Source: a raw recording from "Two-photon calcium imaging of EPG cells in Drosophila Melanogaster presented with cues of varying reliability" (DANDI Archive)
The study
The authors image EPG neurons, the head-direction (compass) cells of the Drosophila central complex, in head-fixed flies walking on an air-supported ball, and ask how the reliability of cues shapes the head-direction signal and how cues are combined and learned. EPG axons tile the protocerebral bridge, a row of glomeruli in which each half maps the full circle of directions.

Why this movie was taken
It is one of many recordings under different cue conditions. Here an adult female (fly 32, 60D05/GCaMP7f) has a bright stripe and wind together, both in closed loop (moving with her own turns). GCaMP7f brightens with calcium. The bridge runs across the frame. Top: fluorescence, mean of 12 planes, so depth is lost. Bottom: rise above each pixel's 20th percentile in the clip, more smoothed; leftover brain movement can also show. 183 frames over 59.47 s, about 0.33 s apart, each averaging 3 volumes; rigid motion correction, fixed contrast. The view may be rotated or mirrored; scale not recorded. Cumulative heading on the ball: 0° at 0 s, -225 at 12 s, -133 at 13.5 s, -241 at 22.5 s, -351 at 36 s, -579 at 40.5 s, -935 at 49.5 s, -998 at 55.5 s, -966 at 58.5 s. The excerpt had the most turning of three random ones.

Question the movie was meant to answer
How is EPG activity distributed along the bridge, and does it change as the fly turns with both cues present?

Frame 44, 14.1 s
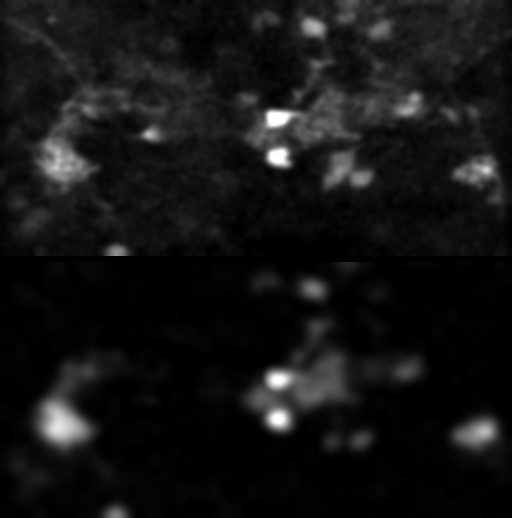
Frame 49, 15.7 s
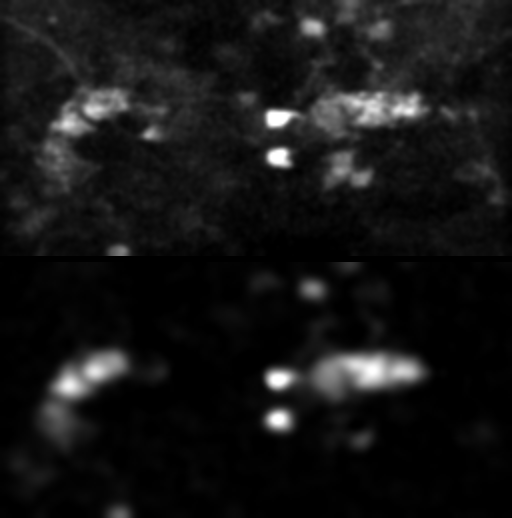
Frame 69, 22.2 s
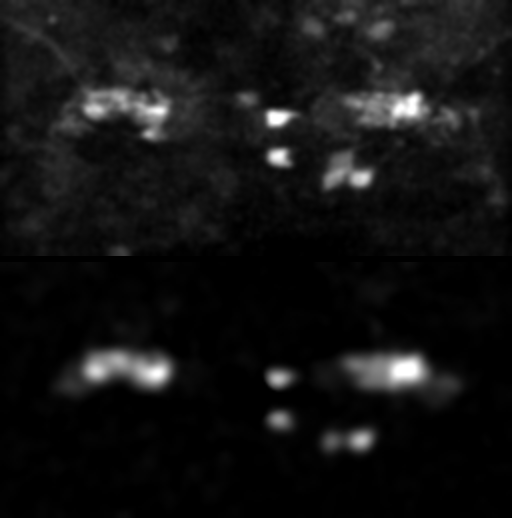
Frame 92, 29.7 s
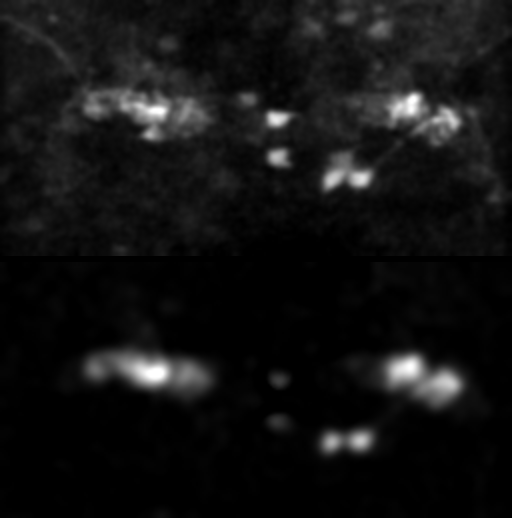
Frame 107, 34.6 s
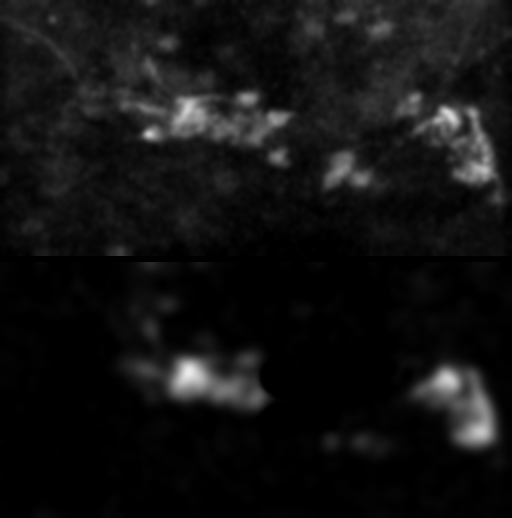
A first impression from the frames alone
The bump rocks forward and back about every 2.5 s while drifting one way. The notes place forward extremes of the bump at 17.6, 19.3, 22.2, 24.8, 27.1, 29.7 and 32.0 s, and retreats at 16.7, 18.3, 20.6, 23.5, 25.8, 28.4 and 30.7 s. After the first cycle the intervals are about 2.3 to 2.9 s, more regular than random weaving would suggest. Sampled heading weaves in the same order between 24 and 30 s, so at least part of the rocking follows behaviour. A rhythmic zigzag with wind present could be a sampling or casting-like steering pattern, with the compass reporting each swing. It could also be a steering loop overshooting a goal direction. Both readings are guesses. The 1.5 s heading samples are too sparse to show whether bump or body leads.

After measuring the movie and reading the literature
Compass bump rocks because the fly is weaving
In one bout of about six cycles in one fly, the internal compass signal rocked back and forth roughly every 2.5 seconds and closely matched the few available readings of the fly's own turning; why the fly weaved so regularly cannot be told from this recording.

A fly's compass is a patch of active EPG cells whose place on the protocerebral bridge stands for heading. In one bout of about six cycles, in one fly and 1 of 6 movies, this patch rocked about every 2.5 s while drifting one way. The decisive recording, ball turning at full rate, is not available, so the cause of the rhythm is untested.

The rocking is real. The two halves move together (velocity r = 0.98) [8] and an independent readout gives the same turning points [29]. From 18.3 s the retreats come 2.3-2.9 s apart; from 19.3 s the swings are about 50-125° of bridge phase [11]. Raw frames show activity stepping between neighbouring glomeruli [24].

It is more rhythmic than irregular turning usually gives: the autocorrelation peak of 0.59 [18] is reached by chance with p = 0.02 or less, even as best of six movies [36]. Two things weaken this. The evenness of intervals alone gives p = 0.02-0.14 [18], and the excerpt was picked for turning, then for looking regular. Outside the bout there is no rhythm [29].

The rocking matches the body. Eleven heading samples follow the bump at r = 0.975 when it is read 0.25 s later [23]. A lag fitted only outside the bout gives the same value, and shifting the bump to 124 other times reaches at most 0.71 [36]. Against this, the match falls to 0.74 for the fast part alone, heading by itself cannot tell 2.55 from 3.64 s [36], and the bump also correlates weakly with sideways image shift (r = -0.36, though the shift is 0.15 px) [23]. The lag mixes frame averaging, indicator and neural delay, so it does not show which leads in the brain.

It does not clearly recur. None of five other movies shows it, but only fly 33 is clean enough to count as a negative [18, 29], and it has loose swings of its own [34]. Heading matching was also poor in four of those five clips; the same fly with wind alone agreed (0.2 s, r = 0.73) [13] but rocked near 1.1 s [18].

Why the fly weaved is open: chance, a steering loop with too much gain [25], an intrinsic oscillator as in ants and moths [22], or a lagging nozzle. Casting has no support. Averaging planes and volumes could not readily create the swing: a faster one folded to this period would be cut to 14% [36].

The nearest paper, the source, already shows bump following heading [9]; rhythmic weaving was not found in passages read [12, 14, 33]. Published turning loses its memory within a second [31, 35]. What is left as new is a single unrepeated behavioural bout, faithfully read out.

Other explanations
Why the fly weaved (these compete with each other):
1. Chance run of irregular turning, about 35%. For: one bout; excerpt chosen for most turning; reader picked it for regularity; interval CV p 0.02-0.14 [18]. Against: autocorrelation beats surrogates even as best of 6 movies (AR(2) p = 0.02) [36].
2. Steering loop overshooting a goal, about 27%. For: a published model oscillates at high gain [25]. Missing: goal and loop delay. Against: the mean drifts forward.
3. Intrinsic left-right oscillator or active sampling, about 23%. For: such oscillators are described in ants and moths [22]. Missing: forward speed and cue tests. Against: not seen at this period in the same fly with wind alone, though that clip is insensitive [18, 29].
4. Apparatus (nozzle lag, ball or leg asymmetry), about 15%. Not testable here. Odour-like casting has no support.

What moved the bump:
5. Rhythm made inside the compass without turning, about 4%. Against: heading match at a held-out lag [36]. For: fast-only match is 0.74, and only 11 samples.
6. Brain motion or readout artefact, about 3%. For: r = -0.36 with sideways shift; depth motion is not measurable after averaging 12 planes. Against: shift SD 0.15 px or less, both halves and PCA agree, heading matches [8, 23, 29].

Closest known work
Nearest: PMC12321575 (opened, source): same preparation and cues, bump tracks heading [9]. Left as new: only one bout of regular, about 2.5 s rocking.

PMC5440168 (opened): E-PG bump tracks turning; P-EN spikes trail rotation by about 123-138 ms; turning-velocity autocorrelation fits a 128 ms exponential, no 2.5 s rhythm [31].

PMC10881397 (opened): goal-steering model overshoots and oscillates at high gain [25]; same idea as a rival, no 2.5 s bump weaving in the passages read.

PMC13641763 (opened): ant scanning model, central complex plus lateral accessory lobe oscillator; cites lateral oscillations in many insects [22]. Different species, no compass imaging in the passages read.

PMC5526672 (opened): walking flies; velocity autocorrelations nearly vanish by 1 s [35].

PMC12778575 (opened): descending steering cells; passages found concern strides [32].

PMC7793622, PMC9360402, PMC4205811: abstracts only.

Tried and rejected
Brain motion and saturation: small residual shift (SD 0.06-0.15 px), bridge essentially unsaturated; two midline cell bodies saturate in 16-30% of pixels and were excluded. Those bodies vary with the bump (r about -0.6), as tuned cells would, but this is not a motion test [8, 23].

Aliasing by frame averaging: a 2.67 Hz swing would fold to 2.55 s but be cut to 14% by the averaging; a true 2.55 s swing keeps 97% [36]. Swings of 50-125° would then need several hundred degrees at 2.67 Hz, so this is unlikely.

Interval CV as proof: rejected, flies 42 and 33 reach 0.09-0.10 by best-run selection [18]. Rhythm throughout the clip: rejected (0.19, 0.13) [29]. Replication in fly 33: too weak, heading match best 0.61 [34]. Period from heading alone: rejected [36].

Averaging and excerpting: mean of 12 planes and 3 volumes cannot readily create a heading-locked swing. Choosing the stretch with most turning raises the chance of finding a turning bout, and reader selection inflates the apparent rhythm.

